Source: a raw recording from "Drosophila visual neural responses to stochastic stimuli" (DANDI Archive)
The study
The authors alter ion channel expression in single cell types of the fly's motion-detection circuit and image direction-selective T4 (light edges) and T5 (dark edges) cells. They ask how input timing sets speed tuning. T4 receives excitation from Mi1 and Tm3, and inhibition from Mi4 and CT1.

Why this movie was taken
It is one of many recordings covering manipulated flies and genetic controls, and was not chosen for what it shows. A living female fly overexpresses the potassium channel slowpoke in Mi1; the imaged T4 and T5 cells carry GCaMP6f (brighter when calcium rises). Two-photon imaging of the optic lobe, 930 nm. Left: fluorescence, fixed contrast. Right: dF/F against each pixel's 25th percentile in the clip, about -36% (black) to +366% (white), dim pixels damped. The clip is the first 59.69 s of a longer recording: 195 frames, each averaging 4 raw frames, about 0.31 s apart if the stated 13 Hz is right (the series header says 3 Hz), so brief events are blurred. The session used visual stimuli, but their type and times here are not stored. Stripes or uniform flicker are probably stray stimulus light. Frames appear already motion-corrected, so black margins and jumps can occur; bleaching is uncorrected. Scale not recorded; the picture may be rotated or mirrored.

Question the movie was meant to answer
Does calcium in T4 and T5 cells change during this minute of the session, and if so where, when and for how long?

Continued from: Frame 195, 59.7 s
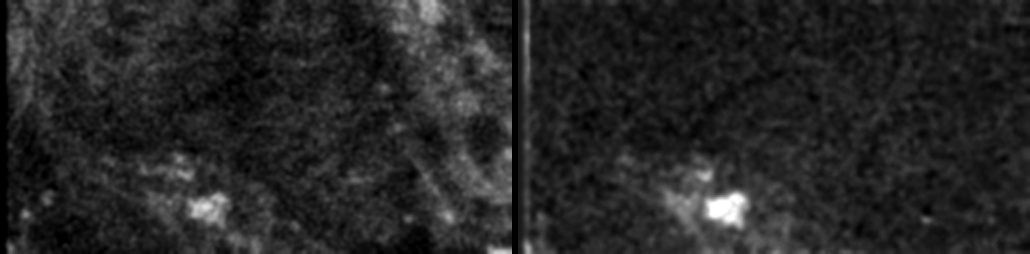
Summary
T4 and T5 compute motion direction by comparing inputs from neighbouring points in the visual field. T4 uses Mi1 and Tm3 excitation with Mi4 and CT1 inhibition. Slowpoke in Mi1 would probably shorten Mi1's drive to T4, whereas T5 lacks direct Mi1 input.

Most T4 and T5 processes stayed near resting calcium. Five episodes of activity began at 11.1, 23.4, 32.9, 44.9 and 59.1 s, the second weaker and the last cut off by the clip's end. In the four seen in full, a bright band of terminals and branches travelled along one strip of the neuropil in about 2 s, with each group brightening as the one behind it faded. The first two started at one edge of the field, the next two at the opposite edge and ran in reverse, and the last returned to the first edge. At 59.4–59.7 s the same swellings lit up in the same order as at 11.4–11.7 s, 48 s earlier. Thin strands beside the strip, probably axons, brightened with the band. An edge crossing the fly's view and exciting neighbouring columns in turn explains this best, because T4 and T5 terminals map visual space across the lobula plate (PMC5047565). Below the top of the scale, places typically kept about half of their peak after 0.31 s and a fifth after 0.62 s, within the 1 to 5 per second reported for GCaMP6 indicators (PMC5138832). The flanking tissue kept its structure through the episodes, apart from small changes near 12.9 and 46.5–47.1 s. The clearest depth or alignment shift was in the first 2 s.

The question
Yes. Calcium changes in brief episodes of about 2.5 to 4 s, separated by quiet periods of roughly 7 to 12 s. They lie on the side of the neuropil away from the flanking tissue, along largely overlapping paths; most places are active for less than 1 s. The best evidence is the orderly crossing in two directions, the repeat after 48 s, the in-place decay and the steady surrounding tissue. Another Mi1-slowpoke fly was active at nearly the same session times, with crossings in the same order of directions, which points to a shared stimulus. A second one and a Mi4-driver control agreed more loosely, and a cac-RNAi control did not. Many peaks exceed the display scale, so amplitudes are lower limits. T4 cannot be separated from T5. Without stimulus logs and matched controls, the clip says nothing about slowpoke's effect on speed tuning.

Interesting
1. Two crossings one way, two the other, then a repeat of the first would fit light and dark edges moving in two opposite directions on a 48 s cycle. High confidence in the directions; moderate in the cycle, since only the start of its repeat is seen; low in which contrast each crossing was. The weaker crossing at 23.4 s could be the contrast these cells prefer less. Test with logged stimuli and edges of known contrast.

2. The neuropil beside the flanking tissue stayed nearly silent. Those processes could belong to another layer, prefer an untested direction or view an unstimulated region; labelling may also be sparse. Moderate confidence in the silence, low in its cause. Test with edges in four directions across the visual field, plus a layer marker.

3. A rounded spot in the flanking tissue brightened with the arbors at 33.2–33.8 s and took about 1 s to lose half of its signal, in place, where neuropil swellings took about 0.3 s. It is probably a T4 or T5 cell body with slower calcium clearance. Moderate confidence. Test by tracing sparsely labelled cells and imaging soma and arbor together.

